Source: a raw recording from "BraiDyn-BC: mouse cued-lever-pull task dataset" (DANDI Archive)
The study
The collection links cortex-wide calcium imaging to behaviour while 25 water-restricted, head-fixed mice learn over 15 sessions to pull a lever with the right forelimb within 1 s of a tone and hold it for a water drop.

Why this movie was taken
It is one excerpt of many, not chosen for its content: male mouse VG1-GC#124 (VGluT1-Cre::Ai162, 119 days old), awake, training day 14. GCaMP6s in excitatory neurons reports population calcium, not single cells, through the intact skull. Olfactory bulbs are at top, visual cortex at bottom, left hemisphere on the left. Left panel: blue-excited fluorescence, fixed contrast. Right panel: blue minus violet dF/F, -6.0% (black) to +21.4% (white), against each pixel's 25th percentile in this clip; some blood-flow signal may remain on vessels. The clip runs 0 to 59.4 s in 199 frames, about 0.3 s apart, each averaging 9 raw frames, so faster events are blurred. Scale not recorded. Tones (0.2 s): 3.8 s (missed), 48.4 s (pull too short), 53.9 s (successful; water at 54.1 s). Lever pulling also occurs in many bouts outside tones, the longest at 38.3-45.1 s; licks at 3.7-4.4, 11.5-11.7, 18.4-18.5 and 54.1-57.6 s. Load-sensor body movement is highest around 38-46 s.

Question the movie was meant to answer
How does activity across the dorsal cortex vary with tones, lever pulls, licking, water and body movement, and where?

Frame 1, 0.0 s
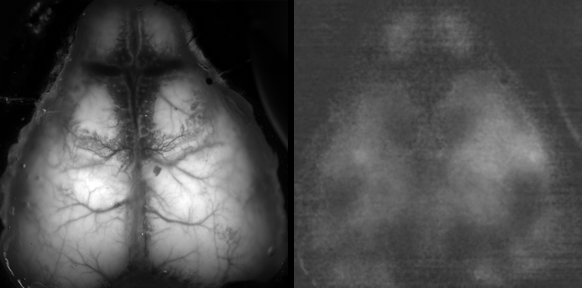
Excitatory neurons across the dorsal cortex and olfactory bulbs of this awake mouse carry GCaMP6s, which brightens when calcium enters firing cells. Each pixel therefore sums many cell bodies, dendrites and axons, weighted toward the upper layers. The raw fluorescence shows both bulbs, the two hemispheres and the dark midline sinus with branching surface vessels, where haemoglobin absorbs light. Frontal and motor areas lie behind the bulbs, somatosensory areas further back and lateral, retrosplenial cortex along the midline and visual cortex at the rear. These areas are linked by thalamic, corticocortical and callosal connections, so activity often rises in matching places on both sides. The right forelimb is controlled mainly by left motor cortex, but in other widefield studies movement, licking and arousal recruit much wider territory. The experiment asks which areas follow tone, pull, lick, water and body movement.

Now, before the first tone, the cortex is moderately and unevenly active. Calcium is above baseline in both bulbs and in a frontal-to-somatosensory band, stronger on the right and peaking at its lateral edge, with a weaker small focus on the left. Medial frontal and much of posterior cortex are only slightly raised. A brief lever pull at 0.1 s falls inside this first 0.3 s average, so limb and postural feedback may already contribute, as may whisker or face input; one frame cannot tell.

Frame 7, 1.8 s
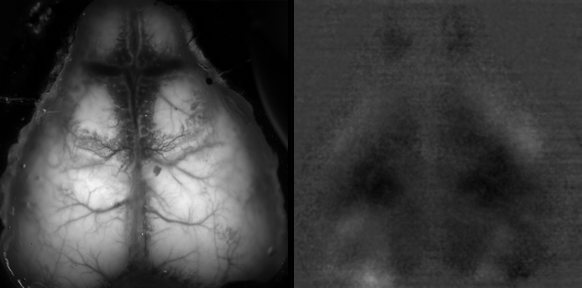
The cortex shifts from broad frontal-somatosensory activity to a quieter state, with activity left in its posterior and anterolateral parts. This follows a brief lever pull at 0.1 s, so the decline probably marks the end of a short movement. Bulbs and somatosensory cortex are both highest at about 0.3 s, but somatosensory cortex is back at baseline by 0.9 s, while the bulbs fade more slowly and reach baseline or just below only at 1.8 s. A brief bout of sniffing could drive the VGluT1-expressing mitral and tufted cells there: in awake head-fixed mice the bulb-wide signal of these cells follows sniff timing even without odour (PMC3610170). Breathing was not reported. By 1.8 s a trough sits in parietal somatosensory cortex on both sides, about 4% below baseline. Because baseline is the 25th percentile, this means unusually low activity for this clip, with some uncorrected blood-flow signal possible.

Posterior, probably visual, cortex instead rises on both sides until about 1.2 s, then fades to a left medial remnant. An anterolateral strip, perhaps face or mouth sensorimotor cortex, also outlasts the decline. Matching bilateral timing suggests shared thalamic, callosal or arousal-related drive being withdrawn, and GCaMP6s's slow decay means firing probably fell earlier than the signal.

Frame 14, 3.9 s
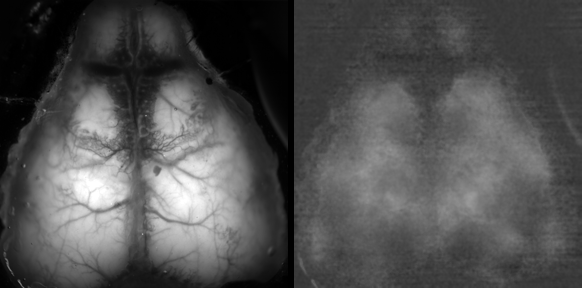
The cortex first sinks deeper into its quiet state, then reverses into a broad bilateral activation as licking begins. By 2.4 s the last visual and anterolateral activity has gone, and by 3.0 s calcium is low in lateral somatosensory cortex, posterior (probably visual) cortex and, after a brief recovery at 2.1 s, both bulbs.

The reversal starts by 3.3 s in frontal and central cortex. At 3.6 s frontal-motor, somatosensory and retrosplenial territories have risen together, and by 3.9 s the signal strengthens laterally and in paired parietal foci, while visual cortex lags.

The first recovery precedes the 3.8 s tone and the first recorded lick at 3.7 s, so the missed tone did not start it. No lever pull is recorded between 0.1 and 5.2 s, so a completed pull did not start it either. Preparation for licking, or an arousal or postural change, probably did. Tone, tongue and jaw feedback may add to the later rise, but 0.3 s averaging cannot separate them. The near-symmetry also argues against a purely right-forelimb command.

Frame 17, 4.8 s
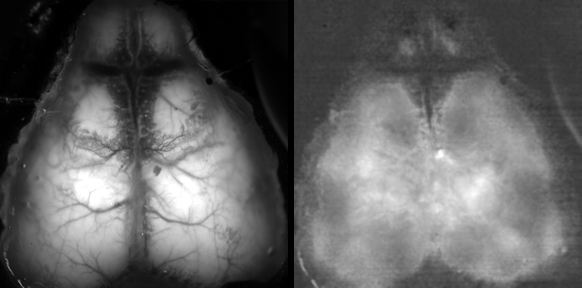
Excitatory activity keeps building across both hemispheres instead of ending with the licks at 4.4 s. It climbs in every frame, by about 2% each 0.3 s, and slightly faster into 4.8 s. It is strongest in right parietal or trunk-hindlimb somatosensory cortex, a more anterolateral left somatosensory focus and the cortex flanking the midline. Visual cortex rises later and less, while paired medial frontal patches and lateral somatosensory patches stay relatively low, so the recruitment is broad but regionally graded. In the bulbs, calcium fades by 4.2 s, then paired posterior foci appear, possibly with a sniff.

GCaMP6s lag could carry some lick-related signal past 4.4 s, but the continued climb suggests added arousal or postural drive, and the load sensor reports more than twice the session's average body movement for 4-6 s. The lever has not yet been pulled, so pull feedback cannot contribute, though preparation for a pull can. The sharp spot beside the midline sits on a vessel junction, and vessel-edge texture sharpens with it, so it is probably blood-flow or brain-motion residue.

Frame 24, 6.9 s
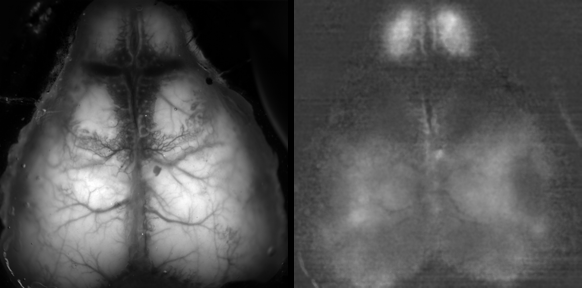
The cortical activation peaks as the mouse begins an uncued lever bout at 5.2 s, then declines while pulling continues, and the olfactory bulbs become the most active territory. Activity beside the midline is strongest at 5.1 s, and by 5.4 s paired parietal foci, probably trunk-hindlimb somatosensory cortex, peak at about 20% above baseline. The left focus catches up with the right, so the earlier asymmetry was brief. Much of the rise preceded the pull, so preparation, licking or posture started it; postural and hindlimb adjustment during the bout, with its sensory feedback, fits the symmetrical parietal peak better than a right-forelimb command alone. The sharp midline signal follows vessel edges and is probably partly blood-flow or motion residue.

By 6.0 s the cortex has lost about a third of its peak signal. Frontal-motor cortex nears baseline by 6.6-6.9 s, before the bout ends at 7.0 s, while somatosensory cortex fades more slowly, leaving a left posterolateral focus and a broad right territory. Slow GCaMP6s decay may prolong this, but regional differences suggest residual sensory input.

Both bulbs rise from 5.4 s, are strong by 6.0 s and stay high as cortex falls. Probably sniffing or odour drives mitral and tufted cells, either independently or as a delayed part of the same behavioural state.

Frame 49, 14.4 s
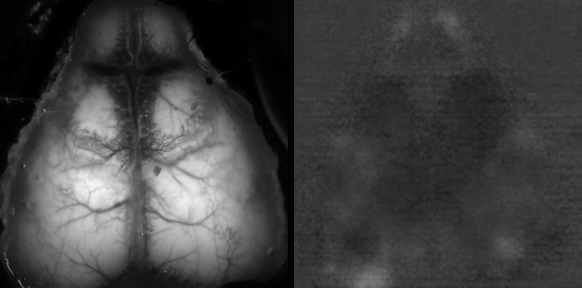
The cortex returns to quiet, then goes through a second broad activation as a lever bout starts at 11.4 s, with licks at 11.5-11.7 s. By 8.1 s most cortical calcium has faded. After a brief pull at 8.2-8.5 s, a weak parietal focus reappears, mainly on the right, and the bulbs rise again to 8.7 s. They stay active through 9.3 s and are quiet by 10.8 s, the left below baseline. Visual cortex brightens on both sides around 10.5 s and lateral somatosensory cortex is modestly raised, while medial posterior cortex, probably retrosplenial, dips.

Frontal-motor and somatosensory cortex jump within the 0.3 s in which the pull and licks begin, and are active on both sides at 12.0 s; medial posterior cortex rises less and fills in by 13.2 s. No tone occurred. Pulling, licking and associated arousal are plausible drivers and cannot be separated here. At 13.2 s a right anterolateral and a left posterolateral focus outlast the rest, suggesting side-specific sensory input, perhaps from whiskers or limbs.

The bulbs rise with cortex but are brightest at 13.2 s, as frontal cortex fades. This repeated order suggests that one behavioural state recruits both with different delays. By 14.4 s nearly everything has collapsed, leaving small visual foci.

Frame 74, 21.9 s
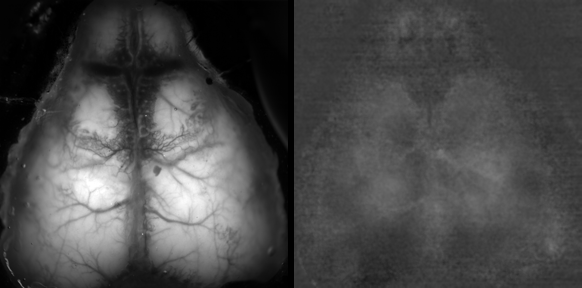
The cortex falls into its deepest quiet state so far, then rebounds front first as the mouse pulls the lever. A faint, diffuse rise accompanies the pull at 15.4-15.9 s; by 16.8 s medial frontal and much of posterior cortex dim while anterolateral strips stay slightly active. By 18.0 s somatosensory cortex, probable visual cortex and both bulbs are far below baseline, with midline cortex relatively spared. This bilateral trough resembles the one before the first licks and probably reflects reduced thalamic or arousal-related drive, perhaps exaggerated by blood flow.

With the pull at 18.3-18.8 s and brief licks at 18.4-18.5 s, frontal and retrosplenial cortex rise first, while parietal and visual cortex are still in the trough. By 18.6-18.9 s activity is broad and strongest anterolaterally. It is short-lived: by 19.5 s frontal cortex is only weakly raised, leaving both bulbs, both posterolateral visual areas and a left parietal focus. Sniffing and renewed alertness could explain the bulb and visual signals. The bulbs brighten further until 20.7 s.

By 21.9 s the bulbs and visual cortex have faded, while frontal and central somatosensory cortex rises modestly as a longer uncued bout begins at 21.6 s. The line in right cortex follows a vessel, so it is probably blood-flow or motion residue.

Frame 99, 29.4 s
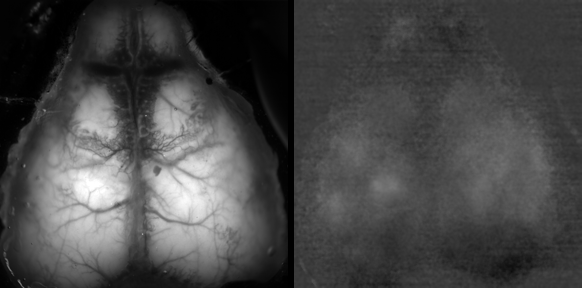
The cortex goes through three activations, each tied to an uncued lever bout, with regional activity between them. During the bout at 21.6-23.1 s frontal and central somatosensory cortex and both bulbs peak at 22.5-22.8 s, with the right side strongest at 23.1 s. Limb or trunk input is plausible, and the bulbs rising alongside cortex shows that their lag is not fixed.

By 24.3 s most cortex is low. During the pull at 25.5-26.2 s paired foci, probably forelimb somatosensory cortex, become active, the right stronger. Right, probably visual, cortex fills with activity at 26.1-26.7 s, about 10% above baseline, and shrinks to an arc along its rear edge by 27.0 s. The left counterpart is much weaker. Input from the left visual field or local spontaneous activity could produce this; shared arousal alone would not.

By 28.2 s the arc is gone: lateral somatosensory and visual cortex and both bulbs sit in a trough, while frontal-motor and retrosplenial cortex have risen, about 0.6 s before the next pull at 28.5 s. Pull preparation or rising arousal could recruit medial cortex first; much of the parietal trough depends on the blood-flow correction. Activity is broad by 28.8 s, and at 29.4 s separate left foci and a broader right territory remain, with right visual cortex still low.

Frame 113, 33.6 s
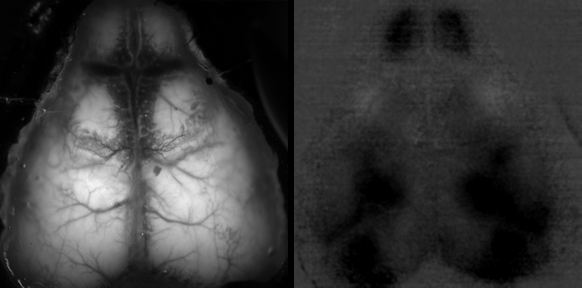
The cortex passes through a brief activation around a short lever pull, then settles into a deep posterior quiet state. At 30.0 s a right parietal focus joins the left one, so that lateralised response becomes paired, and the right visual trough has filled in. By 30.9 s parietal somatosensory cortex and both bulbs have dipped, while frontal, retrosplenial and far-lateral cortex stay raised. Frontal and retrosplenial cortex strengthen around the pull at 31.3-31.5 s, and limb somatosensory cortex joins at 31.5 s. The activation fades as soon as the pull ends: retrosplenial cortex drops by 32.1 s, leaving paired lateral foci, perhaps whisker or face cortex.

By 33.0 s parietal and visual cortex are far below baseline on both sides, with frontal and midline cortex briefly raised; by 33.6 s only weak anterolateral frontal patches remain. This resembles the 28.2 s pattern. Medial and lateral networks may be driven separately, or medial cortex may respond earlier to the same drive. More than half of the parietal depth comes from the blood-flow correction rather than from the calcium channel itself, so haemodynamics could exaggerate it; visual cortex falls in the calcium channel too. The bulbs fall with posterior cortex again, suggesting a shared state change.

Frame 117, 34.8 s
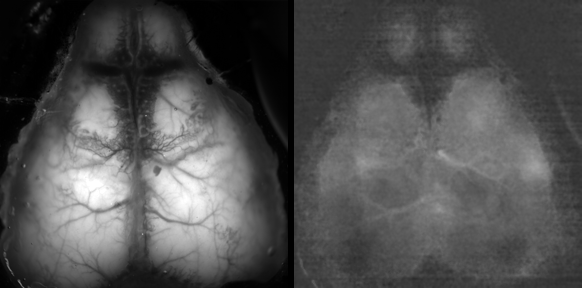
The cortex breaks out of its deep quiet state in a sudden bilateral activation as an uncued lever bout begins at 34.4 s. Until 34.2 s the parietal and visual troughs only begin to shallow, while the anterolateral frontal patches, which had stayed slightly active, strengthen a little. Between 34.2 and 34.5 s frontal-motor and retrosplenial cortex rise together, with a far-lateral right focus, perhaps whisker or face cortex. By 34.8 s activity covers most of both hemispheres, but parietal and visual cortex, the most depressed areas, have recovered least. The bulbs are still slightly low at 34.5 s and pass above baseline by 34.8 s.

No tone or lick accompanies this, so neither is needed for broad recruitment. The timing fits preparation and execution of the pull, with limb and postural feedback reaching somatosensory cortex afterwards. The bilateral spread exceeds a right-forelimb command, so an arousal surge probably adds drive: cholinergic and noradrenergic axons across dorsal cortex become active together with movement in awake mice (PMC10238096). The bright lines follow vessels and probably reflect blood-flow or motion residue.

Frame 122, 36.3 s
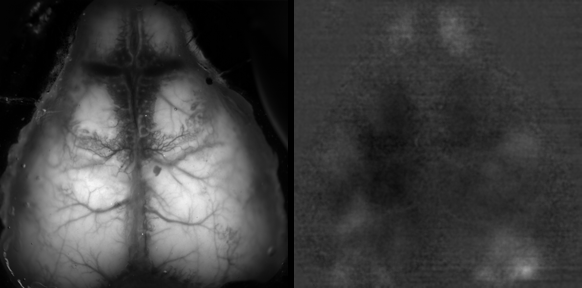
The activation peaks and then, as the lever bout ends at 35.3 s, drains away from front and midline toward the lateral and rear cortex, ending in a new quiet state. At 35.1 s frontal-motor and somatosensory cortex are broadly active, with a compact left somatosensory focus and a wider right territory. Midline and frontal cortex fade first. By 35.7 s activity on the left borders a dim lateral patch, perhaps whisker cortex, then shrinks to its posterior edge by 36.0 s. The bulbs again outlast frontal cortex, peaking around 35.4-35.7 s before fading, consistent with the repeated cortex-then-bulb order and probably sniffing.

Right, probably visual, cortex becomes active at its rear edge from 35.1 s and remains the strongest focus at 36.3 s, with only faint activity on the left. This resembles the 25.8-27.0 s arc, which also accompanied and outlasted an uncued pull, so a recurring local input or visual input during movement is possible. By 36.3 s left motor and parietal cortex have sunk below baseline, more than the right; withdrawn drive could explain this, but residual blood flow may contribute. No tone or lick occurs.

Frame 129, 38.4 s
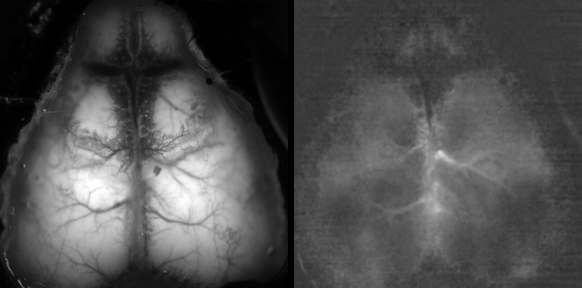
The cortex sinks into a bilateral quiet state, then switches to broad activation as the longest lever bout begins at 38.3 s. The right visual focus shrinks to its rear edge at 36.6 s and is gone by 37.2 s, while the left motor-parietal trough deepens and gains a right counterpart, so the earlier asymmetry was a difference in timing. By 37.8 s frontal-motor cortex has partly recovered, leaving paired parietal troughs. The bulbs are lowest at 37.5 s and still below baseline at 38.1 s.

Frontal, midline and retrosplenial cortex are rising by 38.1 s, and by 38.4 s frontal-motor and lateral sensorimotor cortex are active on both sides, with parietal and posterolateral patches lagging and the bulbs only weakly raised. Recovery starting before the listed pull fits preparation or arousal, with limb and postural feedback probably adding later, though body movement also begins around 38 s. Near-symmetry again exceeds a right-forelimb command. The sharp midline and branching signals follow vessels, so blood flow or brain motion probably inflates the retrosplenial rise.

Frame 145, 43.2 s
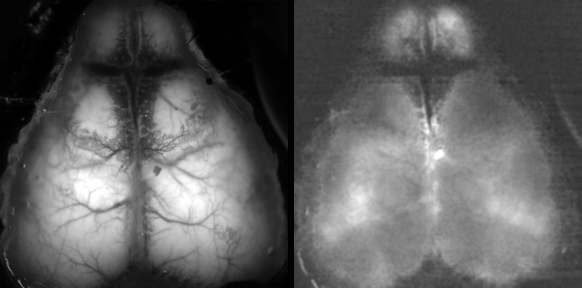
During the long lever bout and strong body movement, the cortex moves from broad activation to sustained posterior sensory activity. By 39.3 s both hemispheres and the bulbs are active, with a compact left focus, probably limb somatosensory cortex. That side fits feedback from the right forelimb, although the right hemisphere is broadly active too.

Frontal cortex fades from 39.9 s. At 40.8-42.3 s its lateral part is at baseline or up to 1% below, while medial frontal cortex stays 2-4% above. Paired posterolateral foci, near the somatosensory-visual border, persist at about 13%. These may be parietal association or posterior whisker cortex, receiving body, whisker or visual input during movement. Continued pulling therefore does not require strong activity throughout frontal cortex; lateral frontal recruitment may follow movement onset more closely. The blood-flow correction lowers the frontal values here, so the fall may be overstated.

By 43.2 s frontal cortex recovers and the left posterolateral focus strengthens, suggesting renewed movement or arousal within the bout. The bulbs stay active from 39 s on, probably through continued sniffing. The sharp midline signal regrows along vessels, so it is probably partly blood flow or motion.

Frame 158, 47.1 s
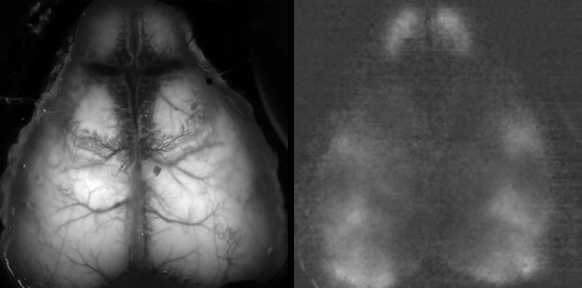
The long lever bout ends in one last bilateral surge, after which cortical activity drains toward lateral and rear sensory areas. At 43.8 s somatosensory cortex is strongly active on both sides, about 20% above baseline, as an elongated left band and a slightly weaker right one, while medial frontal cortex is less raised but reaches its highest level so far. Renewed limb and postural movement probably sends this feedback; the slight left bias fits the right forelimb, but the right-sided activity implies wider body input or arousal.

Lateral frontal cortex is nearly back at baseline by 45.0 s, before the bout ends at 45.1 s, while medial frontal cortex stays moderately raised, again separating lateral frontal activity from continued pulling. Somatosensory cortex fades more gradually, partly through slow GCaMP6s decay. By 47.1 s central cortex is quiet, leaving paired anterolateral (perhaps face or whisker), posterolateral and rear visual foci.

The bulbs stay strong through 46.8 s, then fade, probably as sniffing subsides. The sharp midline signal disappears between 45.9 and 46.5 s, as strong body movement ends. No sideways brain shift accompanies it, so a blood-flow change or movement in depth is its likelier origin.

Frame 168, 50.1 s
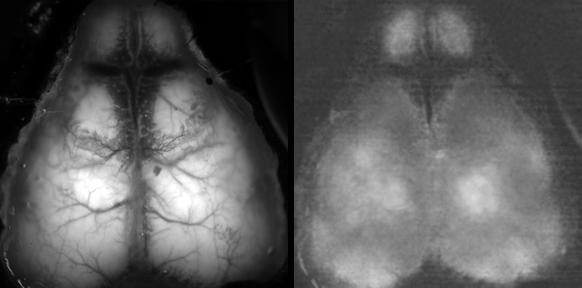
The cortex moves from quiet into broad activation after the 48.4 s tone, and the mouse then pulls too briefly to earn water, its lever bout running from 49.3 to 50.2 s. By 47.7 s central and parietal cortex and both bulbs have dropped, leaving lateral strips and rear visual foci; the left visual focus strengthens by 48.0 s, so it is not tone-evoked.

By 48.6 s frontal and midline signals begin rising, although sharp vessel lines suggest much of the midline increase is motion or blood flow. Lateral sensorimotor cortex is active on both sides by 49.2 s. This first stage lies between tone and pull, so a tone response, arousal or pull preparation drives it rather than feedback from the pull. Paired parietal foci, probably trunk-hindlimb cortex, follow during the bout and peak at 49.8-50.1 s, the right stronger, when movement feedback can contribute. The parietal stage resembles 5.1-5.4 s, again suggesting postural adjustment beyond a right-forelimb command.

With no water or recorded licks, reward is unnecessary for this recruitment. The bulbs rise strongly only by 50.1 s, repeating the usual delay, probably with sniffing.

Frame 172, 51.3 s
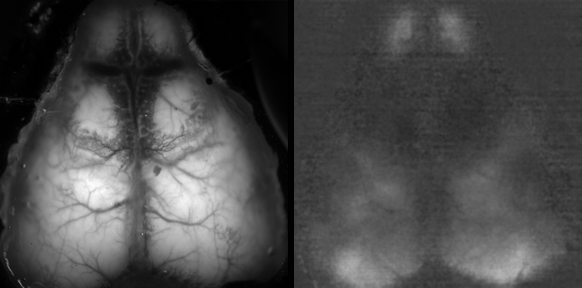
The activation around the failed pull drains from front and midline to rear as the lever bout ends at 50.2 s, leaving probable visual cortex as the most active cortical territory. Parietal foci weaken from 50.1 s while right visual cortex brightens to about 15% at 50.4 s, so this is a late recruitment rather than just slow GCaMP6s decay; left visual cortex simply stays active, as it has since before the tone. Medial frontal cortex dims by 50.7 s and is at baseline by 51.0-51.3 s. The retrosplenial midline also falls low, while parietal cortex fades more gradually, suggesting that sensory input or local activity outlasts motor drive.

By 51.3 s a compact left visual focus and a broader right arc remain. The arc resembles those at 25.8-27.0 and 35.1-36.3 s, but its left partner makes a purely one-sided visual input less likely here. Arousal-related drive or visual input during movement could produce it, with the sides weighted differently each time.

The bulbs peak around 50.4-50.7 s, after parietal cortex, then fade, probably as sniffing subsides. No reward or licks accompany this.

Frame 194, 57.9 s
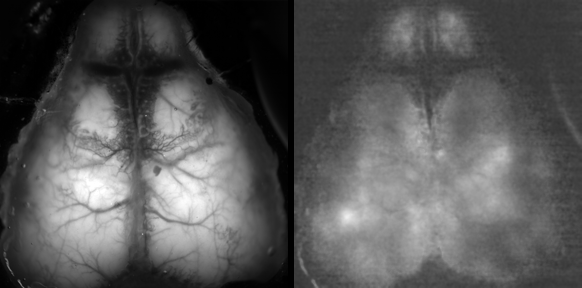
The successful trial switches the cortex from quiet to broad sensorimotor activation. By 52.5 s the bulbs and most cortex are low, but paired, probably visual, foci persist through 55.2 s; since they precede the 53.9 s tone, it did not evoke them.

Tone and pull fall together at 53.9 s, with water and licks from 54.1 s. Within the 54.0 s frame somatosensory cortex has already jumped on both sides, and by 54.6 s lateral frontal and somatosensory cortex are strongly active, while medial frontal patches and retrosplenial cortex stay comparatively low. Limb, tongue and jaw commands with their feedback probably drive this; reward and tone cannot be separated from them. Activity weakens by 55.8 s although licking and the lever bout continue, leaving paired parietal foci, the right broader at 56.7 s. Visual foci fade. The bulbs stay weak, no more than about 5%, through most of the licking, so drinking with the lever held does not by itself bring strong bulb activity.

By 57.9 s, just after licking stops but before the lever bout ends at 58.2 s, medial frontal and retrosplenial cortex rise with a sharp left posterolateral focus, resembling that of the long lever bout. Renewed movement or arousal is likely, though vessel-edge contrast suggests some midline motion or blood-flow residue.

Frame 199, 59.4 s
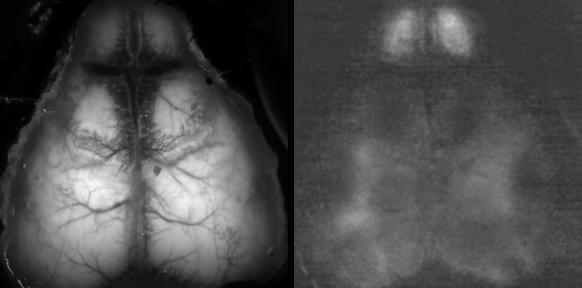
The post-reward activation peaks as the lever bout ends at 58.2 s, then drains from front and midline toward lateral sensory cortex, while the bulbs stay active. By 58.2 s retrosplenial cortex, the left posterolateral focus and a broad right somatosensory-parietal territory have strengthened, without tone or licks; lever release, with renewed movement or arousal, is the likely drive. Medial frontal and retrosplenial signals then fall fastest, medial frontal cortex to near baseline by 59.1-59.4 s and retrosplenial cortex from about 14% to 4%, along with the vessel-edged midline texture, which suggests part of that rise was motion or blood flow. The right territory fades more gradually and the left focus shrinks into a band bordering quieter parietal cortex; lingering sensory input and slow GCaMP6s decay could both contribute.

The bulbs brighten by 58.2 s and remain strong at 59.4 s, the right slightly more, again outlasting cortex, probably through sniffing. Across the clip, broad cortical activation accompanied nearly every lever bout, cued or not, and occurred once with licks before any pull. Shared movement, including the pull itself, and arousal therefore explain it better than tone, water or licking alone.

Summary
Excitatory neurons of the dorsal cortex and olfactory bulbs work as coupled networks, joined by thalamic, callosal and corticocortical connections and probably paced by movement and arousal. Their GCaMP6s signal alternated between deep quiet (1.8-3.0, 18.0, 33.0-33.9 and 37.2-37.8 s) and broad, nearly bilateral activation. Most activations came with lever pulling, mostly uncued (11.4, 18.3, 21.6, 25.5, 28.5, 31.3, 34.4, 38.3 s) and on the rewarded trial (53.9 s). Exceptions were the rise at 3.3-5.1 s, which came with licks before any pull, and that at 48.6 s, which began between tone and failed pull. At pull onset retrosplenial and frontal cortex rose first, forelimb somatosensory and parietal cortex 0.2-0.3 s later and the bulbs last, about 0.6 s behind; front and midline also tended to fade first. Probable visual and lateral sensory foci sometimes persisted alone (47.1, 52.5 s). Slow GCaMP6s decay prolongs these states, and blood flow or movement in depth probably adds the sharp vessel-shaped signals.

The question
Partly. Cortical activity followed body movement closely (correlation 0.82 over 2 s steps), most strongly in posterolateral and retrosplenial cortex and less in anterolateral frontal and visual cortex. Pull onsets were followed by a mean rise of about 4%, and similar rises followed pulls in two other sessions of this mouse. Left and right somatosensory cortex rose together, beyond what a right-forelimb command requires. During the long bout posterolateral cortex stayed high while lateral frontal cortex returned to baseline (40.8-42.3 s). Neither tone, lick nor water was needed (34.8 s). Pulls were not strictly needed either (3.6-4.8 s). The missed tone came after cortex had begun rising; the 48.4 s tone preceded a rise that could be tone or preparation. In another mouse eleven missed tones brought no consistent cortical change. Reward, licking and pulling overlap in the single rewarded trial and cannot be separated.

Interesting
1. The bulbs usually follow cortex by about 0.3-0.6 s and outlast it (5.4-6.9, 35.1-35.7, 50.1-50.7 s), but stay weak during reward licking (54.3-57.3 s). The lag also appears in two other sessions of this mouse. Sniffing after a movement or arousal surge is a guess. Recording breathing and pupil size, and controlling odours, would test it.

2. Right, probably visual, cortex becomes active with a weaker left partner around some uncued pulls (25.8-27.0, 35.1-36.3 s), but with a strong one at 51.3 s. This could be left-field visual input or spontaneous activity. I am moderately sure it recurs, unsure of its source. Eye tracking, darkness and retinotopic mapping would separate these.

3. Retrosplenial and frontal cortex can rise while parietal and visual cortex is still far below baseline, once about 0.6 s before a pull (27.9-28.2 s). Preparation or arousal may reach medial cortex first. Over the clip medial and parietal cortex rise and fall together, so true opposition is unlikely, and part of the parietal trough depends on blood-flow correction; confidence is moderate in the order, low in the cause. Many more pulls at full frame rate, with a calcium-independent fluorophore and pupil tracking, would test it.

